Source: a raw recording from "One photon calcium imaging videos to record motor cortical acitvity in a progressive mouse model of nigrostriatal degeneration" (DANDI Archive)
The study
The authors image primary motor cortex (M1) repeatedly, at several ages, in MitoPark mice, which gradually lose nigrostriatal dopamine neurons, and in controls, during a reach-to-grasp task.

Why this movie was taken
It is one of many recordings collected to compare M1 activity between genotypes and ages; it was not chosen for what it shows and may be uneventful. Control mouse ncb1907, 16-week age point, freely moving; no reach times are given. CaMKII-GCaMP6f, delivered by AAV to excitatory neurons (listed as layer 5 intratelencephalic), brightens as calcium rises with firing. M1 is seen from the side through a prism GRIN lens with a head-mounted one-photon microscope at 20 Hz. Left: fluorescence with out-of-focus glow; any vessels look dark. Right: same field, local dF/F minus its 25 px blur, zeroed at each pixel's 25th percentile, -0.2% (black) to +3.0% (white); active neurons appear as bright spots, but vessel edges can also show with motion or width changes. Excerpt of raw frames 4265-5461 of 24159, 7 averaged per frame (about 0.35 s), 0-59.45 s. Fixed contrast; no motion or bleaching correction. Scale not recorded; orientation may be rotated or mirrored.

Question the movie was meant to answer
Which places in the M1 field change in brightness during the session, when and how often, as a control for comparison with MitoPark mice?

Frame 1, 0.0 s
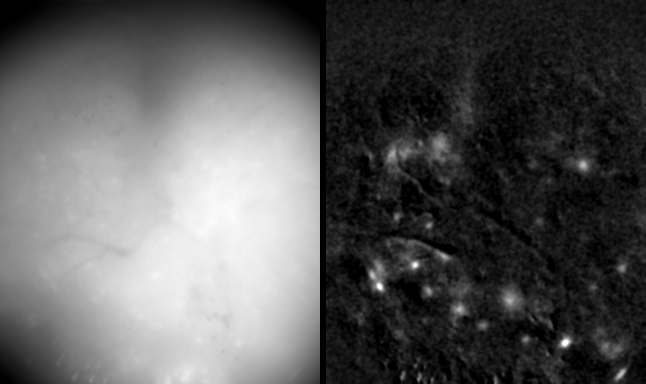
This is the motor cortex of a dopamine-intact control mouse, where excitatory neurons, listed as layer 5 intratelencephalic cells, carry GCaMP6f. These neurons link cortical areas and also project to striatum; in other work, layer 5 intratelencephalic cells of M1 represent well-learned forelimb movement and help fine-tune it (PMC10601372). When a cell fires, calcium enters through voltage-gated channels, GCaMP6f brightens within tens to hundreds of milliseconds, and the signal fades over several hundred milliseconds to about a second as calcium is cleared. Most isolated single spikes go undetected in population imaging with such indicators (PMC8060029), so a clear flash here probably reports several spikes rather than one. Midbrain dopamine reaches this circuit directly and through basal ganglia loops, so the control's pattern is the reference for what MitoPark mice may lose.

Right now activity is sparse: roughly a dozen compact, probably soma-sized spots stand above their own baselines, most of them on one side of the branching vessel, while most of the field stays quiet. The sharpest spots are probably cells near focus; the broader, hazier patches are probably deeper cells or pooled dendrites and axons. Blood absorbs light, so the vessels are dark, and the paired bright and dark edges along them point to slight brain movement or a width change, not firing. One frame cannot tell whether the cells are starting, sustaining or ending their transients.

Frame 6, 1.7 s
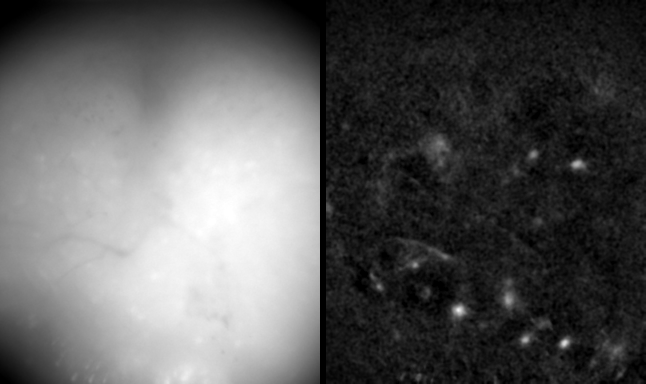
The active neurons are taking turns rather than firing as one population. The cell at the lower margin that was faint at the start brightens within about 0.7 s, holds to 1.0 s, then dims, a complete rise and partial decay that fits a short spike burst followed by calcium clearance. The isolated neuron across the field also climbs, then declines by 1.7 s, while a small neighbour only now becomes distinct. Below the branching vessel, another cell keeps gaining, so it is probably still firing or adding bursts faster than calcium is removed. The hazy patch briefly develops a compact core near 1.0 s, suggesting one cell's burst within pooled, out-of-focus activity.

The spots beside the vessel fade too, but the vessel edges weaken with them, most sharply in the last step. The tissue probably settled back towards its usual position, so part of those spots' earlier brightness may have been movement rather than calcium.

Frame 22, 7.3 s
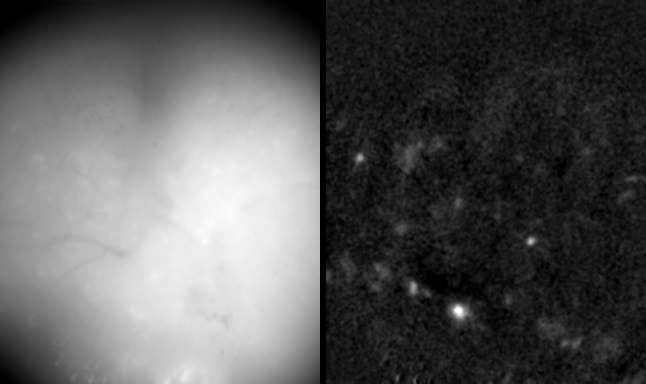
After a brief lull, a set of neurons below the vessel and along the lower margin becomes active together, while one cell stays active throughout. The cell below the branching vessel is bright in every frame from 1.7 to 7.3 s, far longer than one GCaMP6f transient should last, so it is probably firing repeatedly and calcium enters before the previous load clears. Its signal persists whether the vessel edges are strong (4.2 and 5.6-5.9 s) or nearly gone (2.8 and 7.3 s), so movement is an unlikely cause.

Few other cells are lit at 2.1-2.8 s, but from 3.5 s about twice as many are, and they stay bright to about 5.6 s. The lower-margin cell climbs from 2.8 s to a peak near 4.2 s, and the cell beside the persistent one builds from a faint signal at 3.5 s to a peak at 4.5-5.2 s, then fades, as after a burst lasting a second or two. A movement passes at 4.2 s and may add to that moment, but several of these cells are already bright at 3.8 s and remain so at 4.5-4.9 s with weak vessel edges. Shared input or coincident firing is therefore likelier than movement for the swell as a whole.

A cell above the vessel flashes for about a second, from 3.1 to 4.2 s, near the start of this swell. By 7.3 s the set has mostly faded and two other isolated neurons have appeared, so the active set keeps changing.

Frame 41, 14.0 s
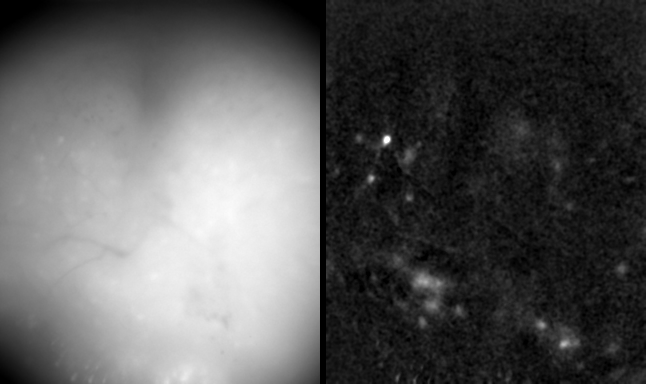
The active set turns over, and the neuron that had fired persistently winds down. That cell below the branching vessel dims from 8.0 to 10.5 s, rallies at 10.9-11.9 s, then is faint by 14.0 s, probably because its repeated bursts thin out and calcium clearance overtakes entry. Its neighbour peaks at 10.5 s as it weakens, so the two are not firing in step.

The hazy patch above the vessel brightens by 8.4-8.8 s, then fades over several seconds. At 9.4 s another spot has a thin, straight process running from it, possibly a pyramidal soma with its apical dendrite, which the side view could reveal.

Not every cell is new. The lower-margin neuron that was bright in the first 5 s, then quiet for several seconds, fires again from 12.2 s and peaks at 12.9 s. By 14.0 s one sharp neuron above the vessel is very bright near others that appeared at 12.9 s, and a group just below the vessel brightens together. The vessel signal, strongest near 8.8 s, is weak by then, favouring calcium over movement, though the group's blur could include pooled neuropil.

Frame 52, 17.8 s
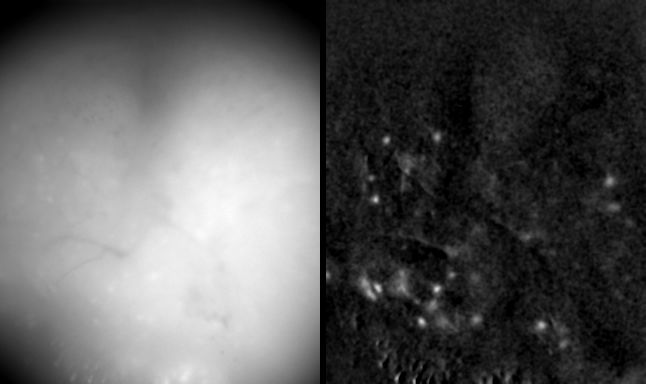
A small group above the vessel flashes together, the circuit passes through a lull, and a different set of neurons is then recruited. At 15.0-15.4 s at least three separate cells above the vessel light up within a frame of each other, while the vessel edges are weak, and all are faint by about 16.1 s. Shared input is a likely cause, though one flash cannot show that they are connected. The sharp neuron near them stays lit throughout but does the opposite: it dims to a minimum at 15.0 s and recovers to a peak at 15.8 s, so it probably fires again before its calcium clears.

The group below the vessel fades steadily and is nearly gone by 15.8-16.1 s, as expected if its bursts end and calcium is cleared. An elongated source below the vessel appears abruptly at 15.8-16.1 s and declines over the next 1.7 s, a fast-rise, slow-decay course typical of a calcium transient. Its shape suggests a dendrite or a tilted soma. A round cell is lit beside it by 17.8 s, while another nearby builds from 16.4 s.

The vessel and lower-margin edges strengthen from 16.8 s, so tissue movement probably adds to the late rise. Still, compact cells far from the vessel appear too, favouring some real recruitment.

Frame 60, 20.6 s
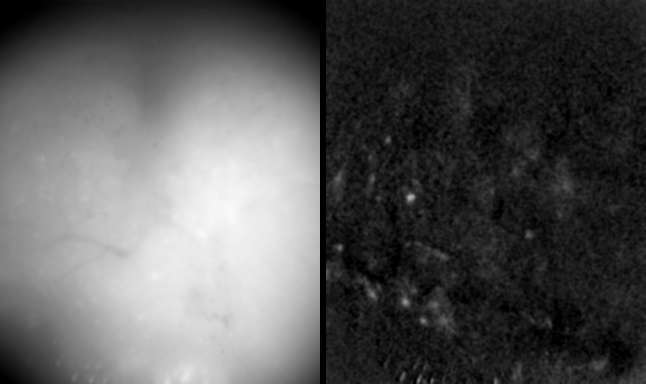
The recruited set now winds down, cell by cell rather than together. Of the two isolated neurons across the field, one fades by 18.9 s, while its neighbour peaks at 18.2 s and declines more slowly. The sharp cell above the vessel instead peaks at 19.2-19.6 s, when many others are already fading, so it probably fires another burst late. Below the vessel, the round cell dims by 19.6 s while the elongated source beside it stays bright, which supports two separate sources. Most of that group is weak by 20.3 s, as expected when spiking thins and calcium is pumped out.

The vessel edges also fade by 19.6 s, so settling tissue probably contributes to the dimming. One spot beside a vessel-like edge outlasts it, favouring calcium there.

At 20.6 s a compact cell above the vessel lights up within one sampled step. The vessel now shows a bright line, suggesting renewed movement, but the cell's isolated, round shape favours a new burst.

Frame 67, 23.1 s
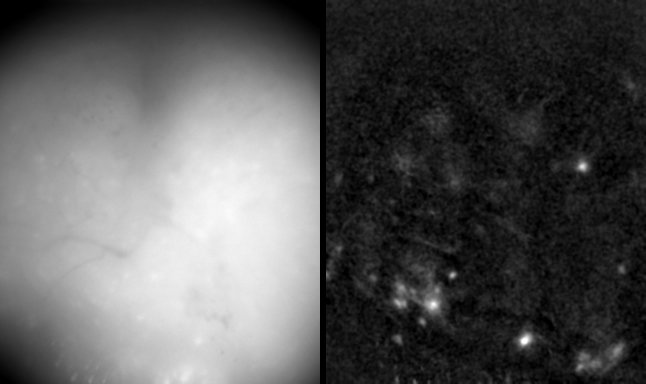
Activity passes through the circuit in brief, staggered turns, moving from cells above the vessel to cells below it. The cell that had just lit up peaks at 21.0 s and is faint by 21.7 s. Two neighbours peak around 21.3 s, and a fourth cell nearer the vessel peaks at 21.7 s. All four are weak or gone by 22.7 s, as expected after short bursts. The last three of these also flashed together at 15.0 s, so they probably share an input or belong to one loosely coupled group. The order could reflect sequential recruitment or input arriving at different delays, and two passes cannot separate these.

Below the vessel, the haze swells to 21.7 s, then a compact core emerges and stays bright to 23.1 s. This is probably a soma firing within pooled neuropil. Two isolated neurons elsewhere climb steeply from 22.7 to 23.1 s, and a cluster at the lower margin builds more slowly.

The vessel darkens sharply at 21.7 s, so movement or a width change may distort the haze beside it. Its edges are weakening when the late cells brighten, which favours calcium there.

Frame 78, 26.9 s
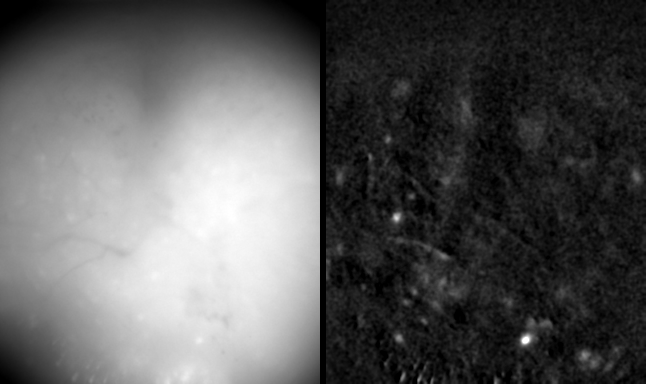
The widest recruitment so far, apart from the first second with its movement, passes through the circuit and dies away, while one cell keeps going. Between 24.2 and 25.9 s roughly twice as many sites are lit as is usual, above, below and at the lower margin. A cell just below the vessel lights up abruptly by 23.4 s, stays very bright at 24.5 s, then fades almost completely by 26.2 s, as expected of a strong burst followed by calcium clearance.

Above the vessel, one cell appears at 24.5 s and four neighbours by 25.2 s; two of these are brighter at 25.5 s, when the first is already dimming. Four of these five are the cells that took turns at 21.0-21.7 s, but the cell that came last then is first now, so the group recurs without a fixed order. That favours shared drive over a rigid chain. The first cell is nearly dark at 26.2-26.6 s but bright again at 26.9 s, so it probably fires a second burst.

The isolated neuron across the field winds down by 25.5 s and the lower-margin cluster fades after 24.5 s. The bright cell near that margin persists throughout, so it is probably firing repeatedly. Vessel edges are weak while most cells light up, favouring calcium. They strengthen from 25.5 s, so the thin lines at 26.9 s are probably moving vessel edges rather than dendrites.

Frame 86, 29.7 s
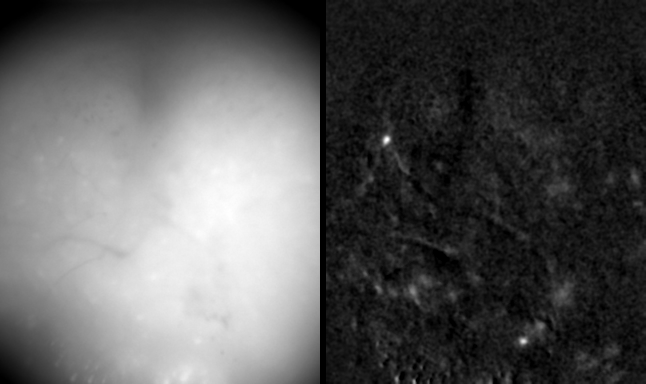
The circuit has another brief surge, goes quiet, then a single neuron fires abruptly. The cell above the vessel, already in its second burst, peaks at 27.3 s, then dims stepwise and is gone by 29.4 s, a roughly two-second decay consistent with calcium clearance after firing stops. The group below the vessel brightens sharply at 27.3 s and weakens by 28.0 s. Vessel edges peak with it, so movement probably adds to that surge, although several compact cores suggest some real firing.

By 28.7 s few cells remain lit. The persistent cell near the lower margin outlasts them but is clearly dimmer by 29.7 s, probably as its firing thins. A hazy source near it emerges by 28.0 s and stays, perhaps an out-of-focus cell.

One neuron appears at 29.4 s and fades as another, barely visible then, becomes very bright by 29.7 s, suggesting a strong new burst. The thin line beside it is probably a vessel edge rather than its dendrite, since similar lines sharpen elsewhere at the same moment.

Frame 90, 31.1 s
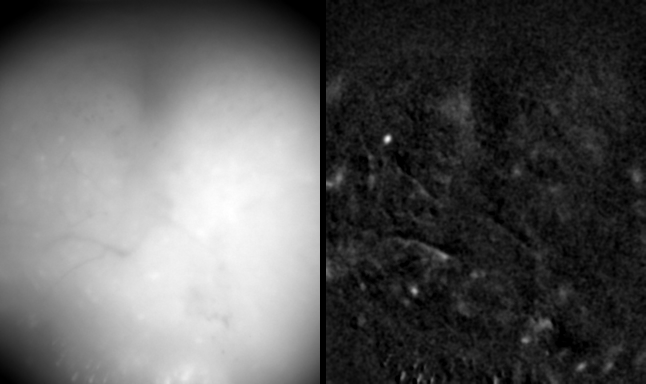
A strong burst in one neuron probably spreads calcium into its processes while other cells take short turns. The cell above the vessel, which lit up at 29.7 s, peaks at 30.1-30.4 s, then shrinks and dims slowly, so it is probably firing several spikes before clearance takes over. A thin process runs from it at 30.1 s, when the vessel edges are almost invisible, and is fading by 30.8 s. It takes a different course from the earlier edge-like line, so this one is probably a neurite, perhaps a dendrite loaded by back-propagating spikes. The small spot that outlasts it along that path could be a swelling or a second cell.

Below the vessel, one neuron brightens sharply by 30.1 s with a dimmer neighbour; both weaken by 31.1 s. The persistent lower cell keeps fading, while another near that margin peaks at 30.8 s. Vessel edges return strongly at 31.1 s, so movement may exaggerate that last dimming.

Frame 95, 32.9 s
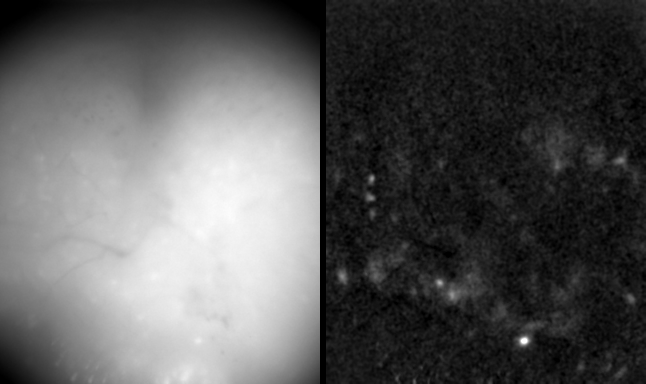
The active set changes again, and the lower-margin neuron that had been fading starts a new strong burst. This is the same cell that stayed bright through the earlier surge: it is at its dimmest at 31.1-31.5 s, climbs through 31.8 s, peaks by about 32.5 s and is still bright at 32.9 s, so several spikes probably add calcium faster than it is cleared. It keeps brightening as the vessel edges vanish at 32.2 s, which argues against movement. Almost nothing else is lit at 31.8-32.5 s, so it fires against a quiet background. The compact source above the vessel and the neuron below it meanwhile fade over about a second, as their bursts end.

Three spots stacked in a row light up in turn: the lower one at 32.2 s, the upper by 32.5 s and the middle at 32.9 s, as the lower dims. Their different time courses favour separate cells over one dendrite filling with calcium. Below the vessel, small cores appear at 32.5 s, and two stand within wider haze by 32.9 s, probably somata among active neuropil. Another hazy patch across the field swells gradually. Weak vessel edges favour real recruitment, though the vessel's slight darkening at 32.9 s may add to the nearby haze.

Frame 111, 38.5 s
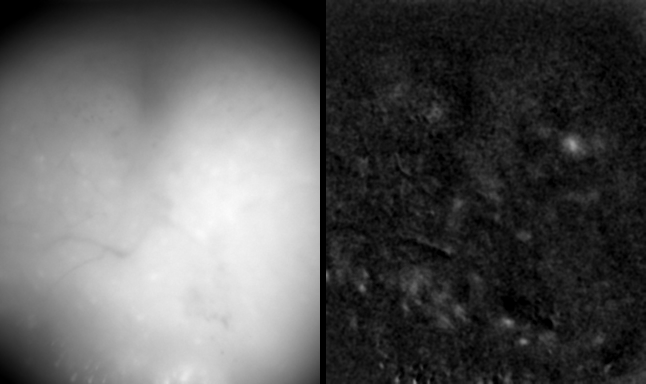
The strongest neuron fires again instead of simply winding down. The cell near the lower margin dims through 34.6 s, flares at 35.7 s while the vessel edges are weak, then fades to 38.5 s, so a second burst probably reloads it with calcium. Its close neighbour is lit at 33.2-34.6 s, nearly dark by 36.0 s just after that flare and bright again by 36.7 s, so the two fire independently.

Above the vessel, another neuron is very bright at 33.9 s and down to about a fifth of its peak by 35.3 s. Strong vessel edges show movement at its peak, but its decay continues after they weaken, favouring calcium. As it fades, the sharp neuron that burst at 30 s fires again, from 34.3 to 36.0 s. In the stacked row, the upper and lower spots return at 35.7 s without the middle one, strengthening the case for separate cells.

Recruitment then shifts to hazy patches far above the vessel, one developing a compact core by 38.5 s, and to brief cells below it, including the neighbour's second burst at 37.1 s. A dark patch at the lower vessel from 37.1 s probably reflects more blood or movement, and may exaggerate dimming nearby.

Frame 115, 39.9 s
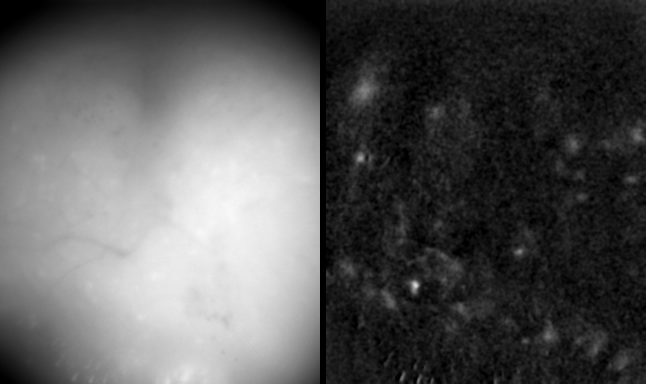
A short burst in one neuron gives way to a longer one in another. The cell just above the vessel flares at 38.8 s with a tapering process pointing toward the vessel, while the vessel edges are weak, so the process is probably a calcium-filled dendrite. Body and process dim together to about two-thirds of their peaks at 39.2 s, but by 39.5 s the process is back near baseline while the body still holds about two-fifths. In other layer 5 neurons, calcium signals also rise and decay more slowly in the soma than in dendrites (PMC6974354), though a tilted cell plus neuropil could look similar.

Below the vessel, one small source lights up by 39.2 s, and a neuron touching it takes over from 39.5 s, climbing through 39.9 s as the first fades. The bright point shifts by roughly a cell's width between them, more than the tissue moves, so these are probably two adjoining cells. The second keeps brightening after the movement at 39.2-39.5 s has passed, favouring repeated spikes.

The bright cell far across the field declines slowly, while neighbours light up near it. A broad patch on the opposite side swells from 39.5 s, probably out-of-focus cells or neuropil. Vessel edges change at 39.9 s, so the faint curved band beside the vessel is probably movement.

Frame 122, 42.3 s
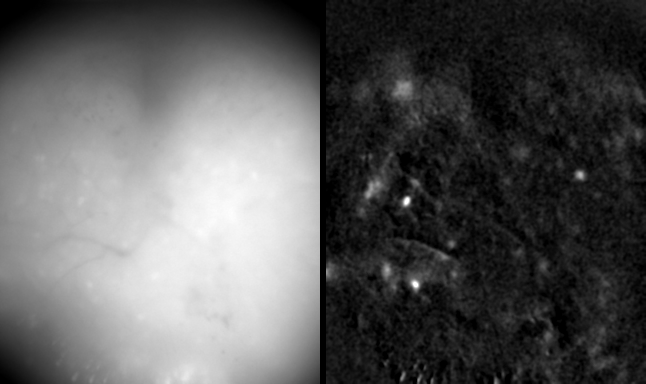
Recruitment moves from one set of neurons to another, while the cell below the vessel keeps firing. That cell stays bright throughout, including when vessel edges are weak at 40.2 s and strong at 40.6-41.3 s, which strengthens the case for repeated bursts. Above the vessel, the cell with the tapering process fires again at 40.6 s: body and process light up in the same place as at 38.8 s and are still clear at 40.9 s, when the vessel edges have weakened. The process is brightest at 40.9 s, just after the body, so calcium in a dendrite is likelier than a vessel edge.

Across the field, another neuron climbs from faint at 40.2 s to a sharp peak by 41.3 s, then dims steadily to 42.3 s, as calcium clearance overtakes entry. A compact neuron above the vessel emerges by 41.6 s and brightens through 42.3 s, so its spikes are probably still adding calcium. An elongated hazy source beside it swells over the same period and becomes beaded, perhaps several blurred cells or a dendrite. The tissue shifts abruptly at 41.3 s and stays displaced, and a dark patch lies next to that source, so its shape is less certain.

The hazy patch far above the vessel fades by 41.3 s, and a separate neighbour brightens by 42.3 s.

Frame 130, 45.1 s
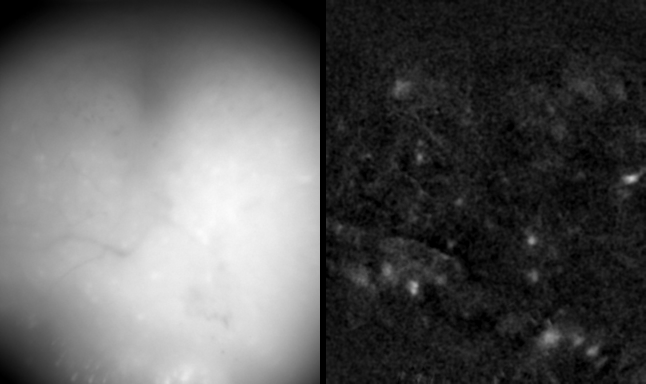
One neuron hands over to another, while a long, hazy structure briefly fills with signal. The compact cell above the vessel holds to 42.7 s, then collapses by 43.4 s as its burst ends. Meanwhile a cell beside the vessel climbs from faint at 42.3 s to a peak around 43.4 s and nearly disappears by 44.8 s. It peaks when the vessel edges are almost absent, so calcium is the likely cause, and a faint thin process beside it could be a dendrite.

The elongated source becomes a continuous band reaching toward the hazy patch by 43.4 s, then fades by 44.8 s. That weakens the separate-cells reading and favours a blurred dendrite or bundle, though a vessel-width change remains possible.

The persistent cell below the vessel finally winds down. The haze around it swells at 44.8 s with the vessel edge, so movement probably contributes. A row near the lower margin builds gradually, while a distant neuron flares abruptly at 45.1 s.

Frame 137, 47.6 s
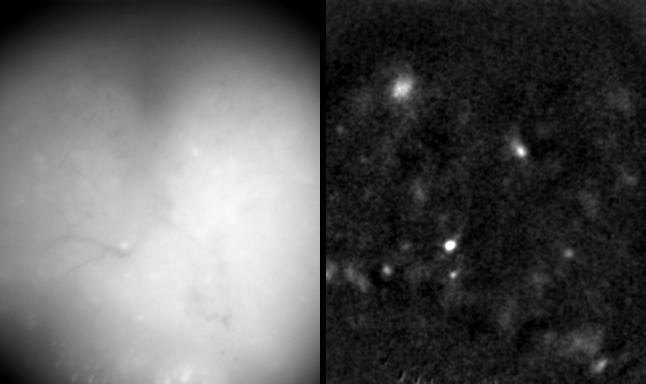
The circuit falls quiet after a movement, then the cell beside the vessel fires its strongest burst. The distant neuron that flared at 45.1 s fades by 46.2 s, as expected after a short burst. The group below the vessel also dims, but vessel edges surge across the field at 45.5 s and vanish by 46.2 s, so settling tissue probably accounts for part of that lull.

Two cells beside the vessel then appear together by 46.9 s. The nearer one is the same cell that peaked at 43.4 s; it brightens steeply to about 5% above its baseline by 47.6 s, more than in its first burst, while its partner stays modest. Its spikes probably keep adding calcium. It stands out even in the raw fluorescence, with vessel edges almost absent, which argues strongly for calcium. The faint thin process running from it is probably a dendrite.

The hazy patch far above rebuilds over the same second, as it also brightened around the cell's earlier burst; it is probably an out-of-focus cell with neuropil. Another neuron, only faintly lit at 46.5-47.2 s, flares by 47.6 s, so recruitment is staggered even within this surge.

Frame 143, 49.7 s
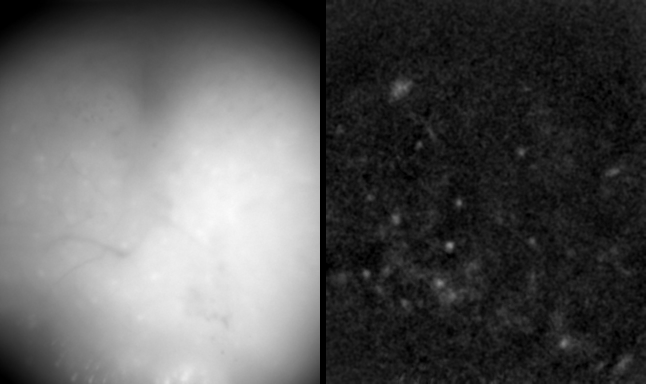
The surge runs down as calcium is cleared, while one further neuron fires a short burst of its own. The bright cell beside the vessel holds through 47.9 s, then shrinks and dims stepwise to a faint spot by 49.7 s. That smooth decline continues across the movement at 48.3 s, when vessel edges sharpen, so it fits calcium clearance. Its thin process and its partner have faded by 48.3-48.6 s.

A neuron just above it appears at 48.3 s, peaks at 48.6 s with a slightly elongated body, then decays over about a second. It is the cell that fired with a tapering process at 38.8 and 40.6 s, so the elongation is probably the same dendrite, filled more weakly relative to the body this time. By 49.3 s that extension is back near baseline while the body still holds more than half its peak. The peak comes after the vessel edges weaken, favouring calcium. The neuron that flared last also loses its surrounding haze before its compact core, perhaps because neuropil or fine processes clear first.

Haze below the vessel swells at 48.3-48.6 s, probably partly through movement. By 49.7 s, small cores there and one near the lower margin appear with edges weak, suggesting new, modest recruitment.

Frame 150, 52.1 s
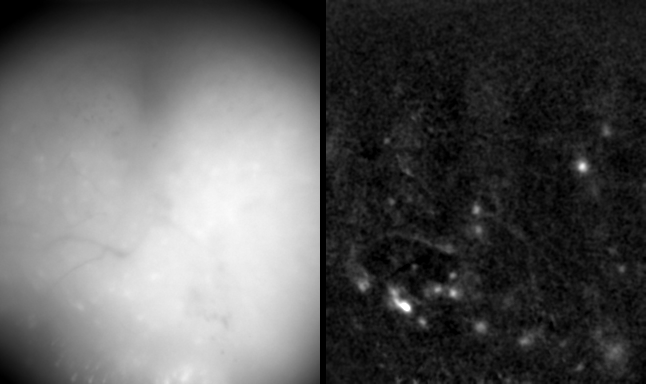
A movement passes through the tissue, and a strong, staggered recruitment follows as it settles. The group of cells above the vessel that fired together around 15, 21 and 25 s lights up again: two brighten at 50.4 s, before the vessel edges peak, and two others are strongest at 50.8-51.1 s. The vessel edges are sharpest at 50.8 s, so movement may alter the later pair's peaks, but all four fade over the next second in a course that fits short bursts.

Below the vessel, an elongated source behaves differently: it is mostly haze at 51.1 s, gains a bright core by 51.4 s and keeps intensifying to 52.1 s while the edges weaken. A spot also appears there in the raw fluorescence, so repeated spikes are probably loading a neuron with calcium. Its long shape could be a tilted soma with a proximal dendrite, or two touching cells. Beside it, one neuron peaks first and its neighbour overtakes it by 52.1 s, so they fire separately.

Across the field, an isolated neuron flares between 51.4 and 51.8 s. The dark area between the vessel branches persists, probably from vessel displacement or widening rather than silenced cells.

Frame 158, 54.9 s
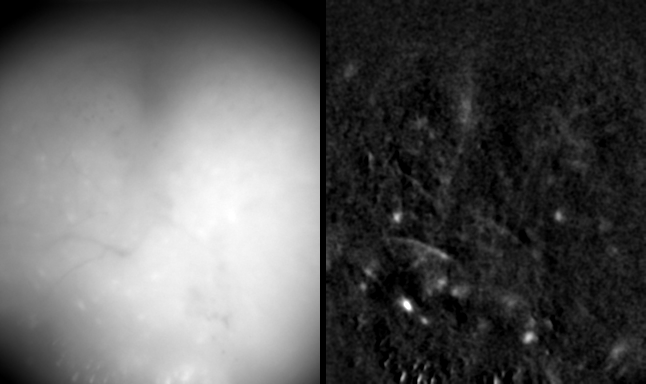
The surge peaks and then runs down, and its strongest neuron keeps firing longest. The elongated source below the vessel stays intense to 53.9 s, then by 54.6 s loses its hazy tail while the compact core remains. Vessel edges are weak at that moment, so this fits a soma whose dendrite clears calcium faster, although a second cell falling silent is still possible. The small neuron beside it peaks around 53.5-53.9 s, then fades.

The familiar lower-margin cell rises from haze at 52.1 s to a bright peak at 53.2 s, then declines as its firing thins. The spot there stays bright because a cell touching it is active from 53.2 s and outshines it by 54.9 s, so two adjoining neurons overlap rather than one firing steadily. Across the field, one neuron fades as its partner peaks around 52.5-53.2 s, and a third takes over from 53.5 s. Above the vessel, a hazy column swells to 53.9 s and nearly disappears by 54.6 s, perhaps pooled dendrites or out-of-focus cells.

Vessel and lower-margin edges surge at 54.9 s, so the new streaks, and the apparent rebound of a cell above the vessel, probably include movement.

